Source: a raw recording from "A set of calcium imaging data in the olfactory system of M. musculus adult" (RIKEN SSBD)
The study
The collection uses in vivo two-photon GCaMP imaging of sensory neurons, their axon terminals in olfactory bulb glomeruli, and mitral/tufted cells, to compare activity during nasal airflow and during odors at several dilutions.

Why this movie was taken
It is one trial of a concentration series that also includes blank trials and mixtures containing valeraldehyde. A living, tracheotomized mouse expresses GCaMP3 (brighter when calcium rises) in mitral/tufted cells; the signal is inferred to come from their dendrites in glomeruli. The odor is a mixture containing benzaldehyde, 1:8100 (inferred from the file label; proportions unknown). Artificial sniffing runs at one cycle per 0.6 s (inferred). Stimulus times are not recorded; onset at about 55 s is inferred from other trials of the series, and offset is unknown. Both panels show the same 509 x 24 µm strip. Top: fluorescence in gray, lightly smoothed. Bottom: dF/F against the mean of 48-53 s; black no change, red +30%, yellow +80%, white +150% or more, blue -25%, cyan -50%. There are 207 frames, 0.106 s apart, each the mean of 3 scans, covering 48.0-69.8 s of a 73 s recording. Motion and bleaching are not corrected, so focus drift or tissue movement can also change the colors. The recording was not chosen for what it shows and may be uneventful.

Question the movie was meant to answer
Does mitral/tufted calcium change around the inferred time of odor delivery at this dilution, and if so where in the strip, in which direction and with what timing?

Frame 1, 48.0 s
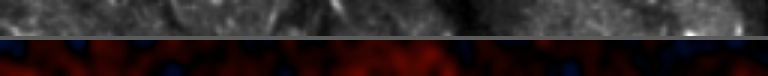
Mitral and tufted cells, the output neurons of the olfactory bulb, are being recorded where their apical dendrites branch into tufts inside glomeruli. Each glomerulus normally gathers axons from sensory neurons sharing one odorant receptor; their glutamate release depolarizes the tufts, calcium enters, and GCaMP3 brightens. Periglomerular and other inhibitory interneurons can hold back both the axon terminals and the tufts, so an odor can also lower calcium. In other work, nasal airflow alone drives sensory input to about half of glomeruli, to differing degrees (PMC13116878), and here the artificial sniff supplies that rhythm every 0.6 s. The trial asks whether a dilute benzaldehyde-containing mixture, probably arriving near 55 s, adds to, suppresses or retimes this ongoing activity.

The tissue is now in its pre-odor state. Patches of finely textured neuropil, probably dendritic tufts of several glomeruli, are separated by dim gaps that could be vessels or unlabelled cells. Calcium sits near its baseline mean almost everywhere; the neuropil patch just beside the widest dim gap is highest, but only by roughly 5-10%. Airflow-driven or spontaneous activity could raise that patch, as could focus drift; one frame cannot separate these, and this moment is itself part of the baseline average.

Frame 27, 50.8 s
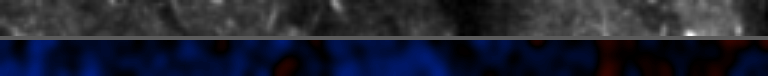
The mitral/tufted tufts are not holding a steady resting level: before the odor, their GCaMP3 signal rises and falls once per sniff, with highs or lows every 0.6 s and no lasting change. The patch beside the widest gap swings most, about 7-10% to either side of baseline; it is low at 48.3-48.4 s, high at 48.6 s, and low again now at about 7% below. The elevation noted earlier was therefore one phase of this cycle.

The patches to its near side swing by about 5%, neuropil beyond the gap by about 4%, and the brightest patch by only 1-3%. All keep the same period, so airflow-evoked receptor input, partly smoothed by slow GCaMP3 decay, is probably driving the tufts with each sniff. Sideways tissue movement at the sniff rate is at most about 0.2 µm, too small to explain the swings easily, although focus movement cannot be excluded. An odor response will have to outlast or exceed this cycling, or shift its timing.

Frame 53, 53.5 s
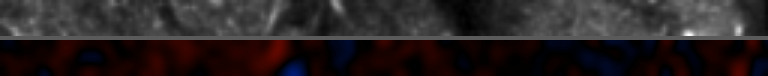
The mitral/tufted tufts keep cycling around baseline, and nothing sustained develops before the inferred odor arrival. Neuropil on both sides of the widest gap goes from low at 50.8 s to about 5-6% above baseline at 51.7 s, is low at 52.6 s, high again at 52.9 s on the near side and low by 53.2 s, so the strict 0.6 s cycle continues without a missed beat. The brightest patch again changes least, probably because its tufts receive weaker airflow drive or its bright resting signal masks small transients.

The two sides do not swing exactly together: neuropil beyond the gap tends to reach its highs about 0.05 s after the near side, and at 51.2 s it is still up while the near side is already falling. This could mean that glomeruli follow the sniff at slightly different phases, as in other work. Adjacent gains and losses beside a bright process at 53.5 s leave room for a small contribution from tissue movement.

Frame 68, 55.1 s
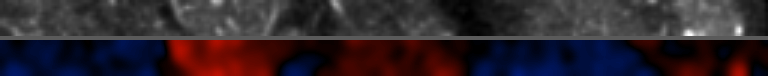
The mitral/tufted tufts of one glomerulus now break from the shared cycling, probably the first sign of odor-driven input. Until 55.0 s the near-side neuropil still swings together, low at 53.7-53.8, 54.3 and 55.0 s with small highs between. Then, within about 0.1 s, calcium in the patch between the narrow curved cleft and the bright oblique process climbs from about 6% below baseline to 15% above on average, up to 20% in places, already beyond its pre-odor highs. The sharp edge at the cleft fits a glomerular boundary, and the responding span of roughly 80 µm fits a single glomerulus: sensory axons of one receptor type would excite the tufts inside while the neighbor stays below baseline. Tissue structures hold their positions, so movement explains this poorly.

The patch beside the widest gap starts upward too, from 8% below to about 7% above, still within its earlier range. The dips across the cleft and beyond the gap are also no deeper than before, so lateral inhibition is not yet needed to explain them. The timing matches the inferred onset, but persistence over several sniffs must confirm a response.

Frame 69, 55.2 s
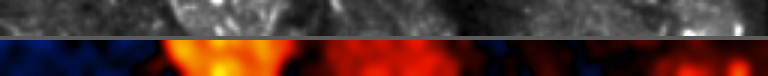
The mitral/tufted tufts of the responding glomerulus are now strongly excited: in about 0.1 s their GCaMP3 signal goes from about 15% to 55% above baseline on average, and higher in the brightest processes, well beyond any pre-odor swing. Calcium rises throughout the patch, from the curved cleft to its slanted far border, while the cells across the cleft stay slightly below baseline. The processes brighten in place, so movement is an unlikely cause. Such a steep, shared rise suggests synchronous receptor input within one sniff, probably amplified by the excitation that tufts of one glomerulus share through external tufted cells, glutamate spillover and gap junctions in other work. GCaMP3 reports with a lag, so the depolarization probably began earlier.

Two other patches respond in the same sniff. The patch beside the widest gap reaches about 25%, more than twice its highest pre-odor value, and the brightest patch about 14%, when it never exceeded 3% before. In a no-odor trial of this series the patch beside the gap also brightens at this time, later and about half as strongly, so part of its rise may come from stimulus switching or residual odor and not from this mixture. Neuropil beyond the gap only returns to baseline, so its previous dip was not sustained suppression.

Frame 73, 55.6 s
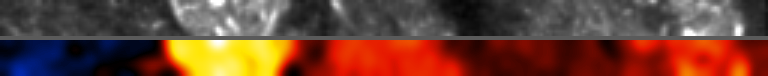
The brightest patch now takes a second step in its response. It had already risen to about 15-17% with the first odor sniff, well above its 3% pre-odor highs, and from 55.4 to 55.6 s it climbs throughout to about 35%. It therefore joined within about 0.1 s of the first glomerulus and built up over a second sniff, perhaps because its receptors have lower affinity for the mixture or because local excitation accumulates.

In the first glomerulus, calcium reaches about 80% at 55.3 s, eases to 72% by 55.5 s and climbs to 94% at 55.6 s, as a new sniff's input adds to calcium not yet cleared. The patch beside the widest gap follows the same dip and recovery between about 23 and 33%. Neuropil beyond the gap also starts to respond, reaching 21% at 55.4 s, over three times its pre-odor highs, before easing.

Cells across the cleft do the opposite: they miss the rise that every earlier sniff produced and stay 4-7% below baseline for about 0.8 s, when earlier lows lasted no more than 0.3 s. In a no-odor trial of this series the same cells rise at this moment. This fits a brief odor-evoked suppression, perhaps lateral inhibition from the excited glomerulus, although nothing here reports inhibition directly.

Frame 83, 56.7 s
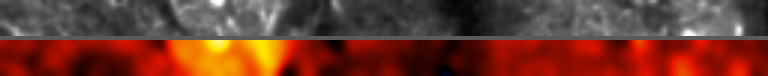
The mitral/tufted tufts of the first glomerulus hold their excitation over successive sniffs, so this now looks like a sustained odor response. Calcium peaks at about 105% above baseline at 55.7-55.9 s, drops to 69% at 56.1 s, recovers to 102% at 56.4 s and drops to 62% at 56.7 s. Highs and troughs one sniff apart fit input renewed by each inhalation. The patch beside the widest gap cycles in step, from 41% and 33% at its highs to 17% and 11% at its lows, so it too stays above its pre-odor level.

Neuropil beyond the gap jumps to about 45% by 55.9 s, far exceeding its pre-odor swings. It is lowest near 56.25 s, when the first glomerulus is already recovering, then rises again. Its tufts therefore run roughly 0.15 s later, a longer lag than before the odor, probably from slower receptor or circuit drive. The brightest patch stays at about 25-37%.

Cells across the cleft leave their brief low and climb to 21% and 23% at 55.9 and 56.5 s, cycling with each sniff about 0.13 s behind the first glomerulus. That is delayed excitation, not sustained inhibition, and the sniff rhythm argues against focus drift. A no-odor trial of the series shows a similar rise in these cells, so the mixture need not be its cause, although there they keep step with the sniff.

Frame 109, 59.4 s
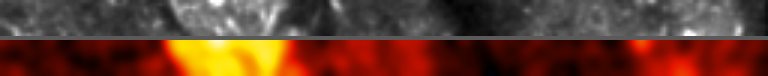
The mitral/tufted response is narrowing to the first glomerulus, which keeps being re-excited about four seconds after it began. Its tufts peak with every sniff, but the peaks shrink steadily, from about 97% above baseline at 57.0 s to 91, 87, 86 and 81% by 59.4 s, while the troughs sink to about 45-50%. Gradual receptor adaptation or growing local inhibition could reduce the drive.

Neuropil beyond the widest gap declines faster: its sniff peaks fall from about 30% at 57.1 s through 21, 15 and 10% to 11% at 59.5 s, with no abrupt switch. Cells across the cleft fade in parallel, from about 16 to 8-9%, still lagging the first glomerulus. The brightest patch eases more gently, to about 12-21%. The patch beside the gap keeps swinging between about 2-8% and 20-27%, so its average of roughly 12-18% remains above baseline.

A compact round body at the glomerulus's far border starts to brighten, from about 15% at 57 s to 45% at 59.4 s, with little or no sniff rhythm. It brightens in place, so a juxtaglomerular soma integrating input slowly is more likely than a structure sliding into view.

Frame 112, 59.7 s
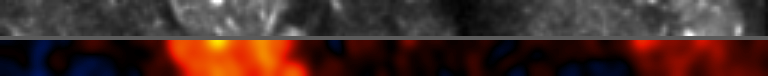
The mitral/tufted tufts of the first glomerulus enter another trough between sniffs: calcium falls from roughly 80-100% to about 50-65% above baseline, mostly within the first 0.2 s, then levels off. This low comes 1.2 s, or two sniff cycles, after the one at 58.5 s, supporting sniff-renewed input. The tufts stay well above any pre-odor level, so this is not yet the end of the response.

The patch beside the widest gap falls at the same time, from about 20% to near baseline. Neuropil beyond the gap holds near 10% until 59.5 s and reaches baseline only by 59.6-59.7 s, in keeping with its later phase. The brightest patch eases to about 10-20%, and cells across the cleft end slightly low, within their usual fluctuation.

The first glomerulus and the patch beside the gap each lose a similar fraction of their total fluorescence, about 15-20%. Slight focus movement may therefore add to calcium clearance between sniffs.

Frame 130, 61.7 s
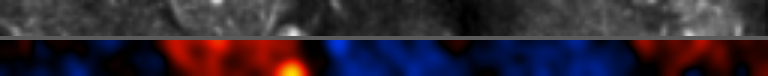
The first glomerulus's response now weakens and then drops sharply, probably because odor-driven receptor input stops. Its tufts still cycle fully with each sniff, with highs shrinking only gradually from about 76% at 60.0 s to 72% at 60.6 s and 68% at 61.1-61.2 s, each rebounding by about 30% of baseline. From 61.3 s the signal falls without interruption, to about 17% on average by 61.7 s. Odor ending is the simplest reading; receptor adaptation or growing inhibition would be expected to shrink the highs more gradually.

The fall begins no faster than the earlier drops between sniffs, and its roughly exponential course, with a time constant of about 0.3-0.4 s, fits calcium and GCaMP3 clearing without fresh input. The patch beside the widest gap drops to about 10% below baseline at the same time, and neuropil beyond the gap to about 8% below. In a no-odor trial of the series the patch beside the gap also loses its elevation at about this time, which suggests a stimulus switch shared by trials. Rebound inhibition could deepen these lows.

The compact body at the glomerulus's far border continues its slow climb, from about 40-45% to 65% on average, unaffected by the collapse beside it. A juxtaglomerular soma with slower calcium fits this best. Recovery of the tufts at the next sniff would argue that the response has not ended.

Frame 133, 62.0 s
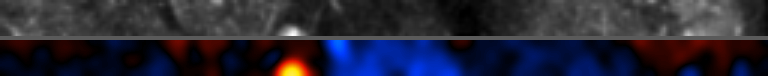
The first glomerulus's tufts have now lost almost all their odor-driven calcium, and the expected sniff rebound does not come. Highs at 60.0, 60.6 and 61.1-61.2 s predict another near 61.8 s, yet the signal falls steadily, from about 17% above baseline to 2% by 62.0 s. Receptor input has therefore probably ceased or become too weak to re-excite the tufts, leaving calcium and GCaMP3 to clear. Odor offset is the simplest cause, but inhibition remains possible.

The patch beside the widest gap misses the same beat and sinks further, to about 16% below baseline on average, past its pre-odor lows of about 10%. Neuropil beyond the gap stays flat at 6-8% below. Cells across the cleft, however, still make their small sniff high at 61.8 s, so airflow has not stopped. Local inhibition or a temporary loss of receptor drive could explain the silent patches better than a pause in airflow. The brightest patch eases to about 3%.

The compact body stays high, climbing to nearly 80%, uncoupled from the emptying tufts, as expected for a soma with slow calcium dynamics.

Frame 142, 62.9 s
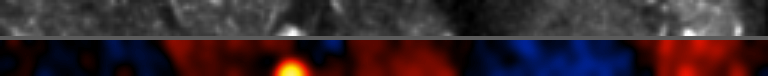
The mitral/tufted tufts of the first glomerulus have settled back near their resting calcium, so the strong odor response is over. They make only small swings, about 2-3% above baseline at 62.3-62.4 s, 5% below at 62.7 s and 7% above by 62.9 s. That is the size and the 0.6 s rhythm of pre-odor cycling, so airflow probably still drives them without the odor's extra input.

The patch beside the widest gap bottoms out at about 19% below baseline at 62.1 s, then resumes cycling: near baseline at 62.4-62.5 s, low at 62.7 s and about 10% above by 62.9 s. Its deep low was therefore temporary, as a short spell of post-odor inhibition or lost drive would be.

Neuropil beyond the gap stays about 5-9% low with little cycling; lingering inhibition or receptor adaptation could do this. The brightest patch instead starts rising again, from 5% to about 15-17%, perhaps a late rebound. The compact body levels off at about 80-90% without cycling. It keeps its position, and a body here follows a similar slow course in other odor trials of the series, so a soma with prolonged calcium is more plausible than a chance focus change.

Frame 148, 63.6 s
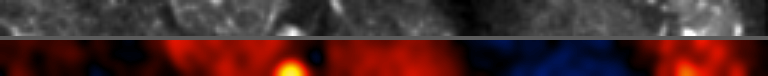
The mitral/tufted tufts are cycling with the sniff again, and a second, smaller calcium rise is now building on that rhythm. The first glomerulus is about 10% above baseline at 63.0 s, near baseline at 63.2-63.3 s and 19% up by 63.6 s. The patch beside the widest gap follows the same course, from 13% to slightly below baseline and then 19%, and the brightest patch goes from about 15 to 10 and then 23%. Highs 0.6 s apart fit airflow-timed receptor input, but these latest ones exceed the pre-odor highs of 7, 10 and 3% in the three patches. The no-odor trial of this series shows no such late rise. Rebound from inhibition, recovery from adaptation, or traces of odor still clearing from the nose could each cause it; small transients after odor have been put down to incomplete clearance in other work (PMC6597857). It remains far below the main odor response.

Cells across the cleft swing only within their pre-odor range, which argues against a shift of the whole tissue.

Neuropil beyond the gap remains about 5-9% low and barely joins in, although it cycled before the odor. Lingering inhibition or receptor adaptation could mute its airflow response. The compact body stays at about 80-85%.

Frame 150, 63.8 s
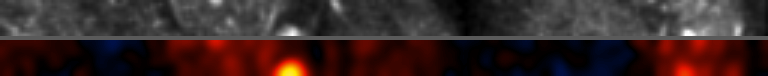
The mitral/tufted tufts fall toward the next trough of their post-odor cycling. The patch beside the widest gap goes from 19% above baseline at 63.6 s to 16% and then 7%, while the first glomerulus eases from 19 to 13%. This fall follows the lows near 62.7 and 63.2-63.3 s at sniff spacing, so the airflow rhythm continues. Because both patches are still above baseline this far into the fall, the smaller post-odor rise seems to persist beneath that rhythm.

Neuropil beyond the gap moves the other way, from about 5% below baseline to within 1-2% of it. Its tufts may again be following the sniff with a delay, as during the odor, which weakens the earlier idea of steady lingering inhibition, but opposite effects of tissue tilt could also do this. The brightest patch eases from 23 to about 14%, and cells across the cleft return to baseline. The compact body eases slightly, to about 76%, and does not join the cycle.

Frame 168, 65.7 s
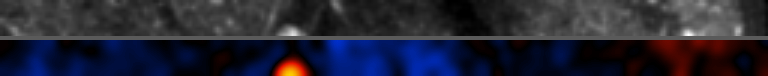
The mitral/tufted tufts keep following the sniff cycle while the small post-odor rise fades. The patch beside the widest gap peaks about 18% above baseline at 64.2 s, 7% at 64.7-64.8 s and only at baseline by 65.4 s, and its lows deepen from near baseline to about 12% below by 65.7 s. The first glomerulus declines in step, with peaks of 17, 16 and 9% and then a low slightly below baseline. The brightest patch fades from about 22 to 5% with the same pulses, so its late rise was also temporary.

The highs lie one sniff apart, so airflow probably still drives the tufts. Neuropil beyond the gap is instead low at 64.1 and 64.6-64.7 s and slightly above baseline at 64.4 and 64.9 s, supporting a phase delayed by about 0.12 s over steady inhibition, though tissue tilt could also oppose the two.

The patch beside the gap ends below its pre-odor average. A no-odor trial of the series shows a similar late sag there, so weakening airflow drive, bleaching or focus drift are as likely as post-odor inhibition. The compact body eases to about 60%, consistent with slow calcium clearance.

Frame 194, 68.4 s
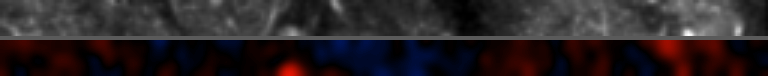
The mitral/tufted tufts keep following the sniff without any renewed odor response. The first glomerulus and cells across the cleft are 2-7% below baseline at 65.7-65.8 s, about 4% above at 66.6 s, 6-8% below by 67.5 s and near baseline again at 68.4 s. Lows and highs each 1.8 s apart fit three 0.6 s cycles, and their size is that of the pre-odor rhythm. The patch beside the widest gap cycles around a lower level, with highs of about 1-5% below baseline and lows of about 15% below.

Neuropil beyond the gap has resumed cycling around a level slightly above baseline, with highs of about 6-9%, for example at 66.7 and 68.0 s, while the near side is falling. This supports its delayed phase, by about 0.1 s, and argues against lasting inhibition, though tissue tilt could still contribute. The brightest patch eases to about 2-12% up.

The compact body falls smoothly, from about 60% to 23% on average, without clear cycling and without moving. A slowly clearing juxtaglomerular soma fits this well.

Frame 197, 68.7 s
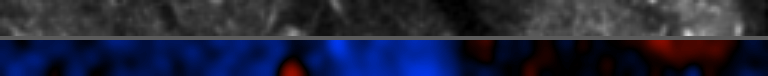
The near-side mitral/tufted tufts fall together into another trough of the sniff cycle. Within 0.3 s the first glomerulus goes from baseline to about 9% below, the cells across the cleft from 3% above to 6% below, and the patch beside the widest gap from 4% to about 16% below. This low comes 1.2 s, or two cycles, after the one at 67.5 s, so a pause in airflow-driven input still fits. The patch's low is about as deep as at 62.0 and 67.5 s, so it is probably a recurring phase and not new inhibition.

Neuropil beyond the gap instead rises to about 6% at 68.5 s, as the near side is already falling, then returns to baseline by 68.7 s. That again supports a delay of about 0.1 s. Focus movement could contribute to the near-side fall, which is of ordinary size for this rhythm.

The brightest patch is only 3-5% above baseline, and the compact body continues to dim, from 23 to about 14%.

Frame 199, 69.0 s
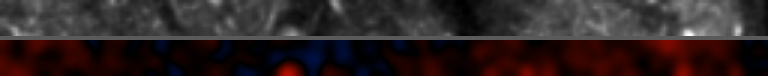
The mitral/tufted tufts rebound together from the trough, as the next sniff's airflow would predict, and the odor response does not return. Within about 0.2 s the patch beside the widest gap climbs from about 16% below baseline to just above it, the first glomerulus goes from 9% below to roughly baseline, and cells across the cleft reach about 4% above. The previous near-side high was at 68.4 s, so this one fits a 0.6 s cycle and stays within the pre-odor range.

Neuropil beyond the gap is still around baseline at 68.8 s, when the near side is already recovering, and reaches about 5% by 69.0 s. A lag of roughly 0.1 s still fits, and two offset cycles can overlap near their highs as here. Shared focus movement could add to the rise.

The brightest patch stays modestly raised, at about 6%. The compact body, at about 14-20%, shows no change beyond its frame-to-frame scatter.

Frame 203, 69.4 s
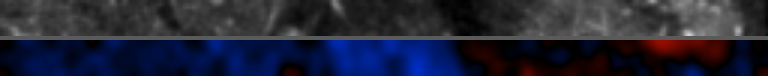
The near-side mitral/tufted tufts drop into the next sniff trough, while neuropil beyond the widest gap peaks later, which again separates the two in phase. The patch beside the gap is already slipping at 69.1-69.2 s and reaches about 13% below baseline by 69.4 s. The first glomerulus follows to about 7% below, and cells across the cleft are still slightly raised at 69.1 s before sinking to about 5% below. This low comes one 0.6 s cycle after the one at 68.7 s, so a gap in airflow-driven input still fits.

Neuropil beyond the gap climbs to about 10% at 69.1-69.2 s and returns to baseline by 69.4 s. The shared high at 69.0 s was therefore probably an overlap of two offset cycles, not mainly whole-field movement.

The brightest patch is back near baseline on average, with small neighboring gains and losses that slight movement could produce. The compact body has nearly faded, to about 3%, and no odor response returns.

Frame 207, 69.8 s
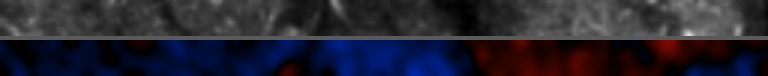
The near-side mitral/tufted tufts complete one more sniff-paced swing, and the recording ends without the odor response returning. The first glomerulus and the patch beside the widest gap recover from their lows to roughly baseline by 69.6 s, 0.6 s after the previous high, then fall again to about 4% and 10% below by 69.8 s. Cells across the cleft reach about 3% above baseline at 69.6 s and sink with them.

Neuropil beyond the gap is still at baseline at 69.5 s, then climbs to about 5% by 69.8 s while the near side falls, again fitting a delay of 0.1-0.2 s. Tissue tilt remains possible. The compact body stays about 5-10% above baseline, its slow calcium rise almost fully spent.

Overall, one glomerulus gave a strong, sniff-modulated calcium rise from 55.1 to about 61.3 s. The brightest patch and neuropil beyond the gap responded more weakly, the patch beside the gap and the cells across the cleft rose in ways a no-odor trial also shows, and a smaller rise followed from about 63 to 65 s in three patches. Suppression was limited to one missed sniff high across the cleft and short lows after the response.

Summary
Mitral and tufted cells receive glutamate from olfactory sensory axons on dendritic tufts in glomeruli, and GCaMP3 reports the resulting calcium rise. Before odor (48 to 55.0 s), all neuropil patches cycled at the 0.6 s sniff period, by about 7-10% beside the widest gap, 5% elsewhere and 1-3% in the brightest patch, probably from airflow-driven input plus some tissue movement. At 55.1 s one patch with a sharp edge at the curved cleft, probably a single glomerulus, broke away. It reached 55% above baseline by 55.2 s and about 105% at 55.8 s, then peaked with every sniff, the peaks shrinking steadily to 68% at 61.1-61.2 s. The brightest patch rose in the same first sniff and reached 37% with the second; the patch beside the gap reached 41%; neuropil beyond the gap reached 45% at 55.9 s and faded by about 60 s. Cells across the cleft first missed a sniff high, then rose to about 23%. From 61.3 s the first glomerulus decayed to baseline within about 0.8 s. A smaller rise of about 20% followed in three patches at 63-65 s, and pre-odor-like cycling then continued to 69.8 s. A compact body at the glomerulus's border rose slowly from about 55-57 s, peaked near 63 s and had almost faded by the end.

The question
Yes for the first glomerulus: calcium rose about 0.1 s after 55.0 s and stayed high until 61.3 s, some ten times its pre-odor swings at the peak and within a stable boundary (compare 48.0, 55.6 and 62.0 s); a no-odor trial of the series shows nothing there. The brightest patch and neuropil beyond the gap also rose well beyond their pre-odor range and hardly or not at all in that no-odor trial. The patch beside the gap and the cells across the cleft rose too, but the no-odor trial shows rises of about 30% in both, so these cannot be credited to the mixture alone; airflow change or residual odor at stimulus switching are possible. Suppression was brief: cells across the cleft stayed low through one sniff at 55.0-55.6 s, and the patch beside the gap dipped to 19% below baseline at 62.1 s. Timing also changed: neuropil beyond the gap lagged the first glomerulus by about 0.04 s before odor and 0.15 s during it. Stimulus times are unrecorded and this is one odor trial against one no-odor trial, so repeats are still needed.

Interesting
First, the compact body rose over about seven seconds, kept rising as the neighboring tufts emptied (61.7 s) and had nearly faded by 69.8 s. It brightened without moving, and a body there took a similar slow course in three other odor trials, weakly in the no-odor trial. A juxtaglomerular soma with prolonged calcium is the likely reading. Confidence is moderate; imaging a volume with a calcium-insensitive reference dye would exclude an odor-linked focus change.

Second, a second, smaller rise appeared at 63-65 s in the first glomerulus, the brightest patch and the patch beside the gap, after the main response had ended. It was absent from the no-odor trial, while other odor trials show late rises in some patches. Rebound, recovery from adaptation or odor still clearing from the nose could cause it; responses to odor offset are known in juxtaglomerular neurons (PMC3578271). Confidence is high that it occurred, low for the cause; varying odor duration and imaging sensory axon terminals would help.

Third, the mixture retimed activity as well as raising it. Neuropil beyond the gap and cells across the cleft shifted later in the sniff by about 0.1-0.2 s during the response, relative to the first glomerulus, and not in the no-odor trial. Slower receptor drive or early inhibition could delay them. Confidence is moderate, because the shift is only one or two frames; faster, motion-corrected imaging with repeats would test it.

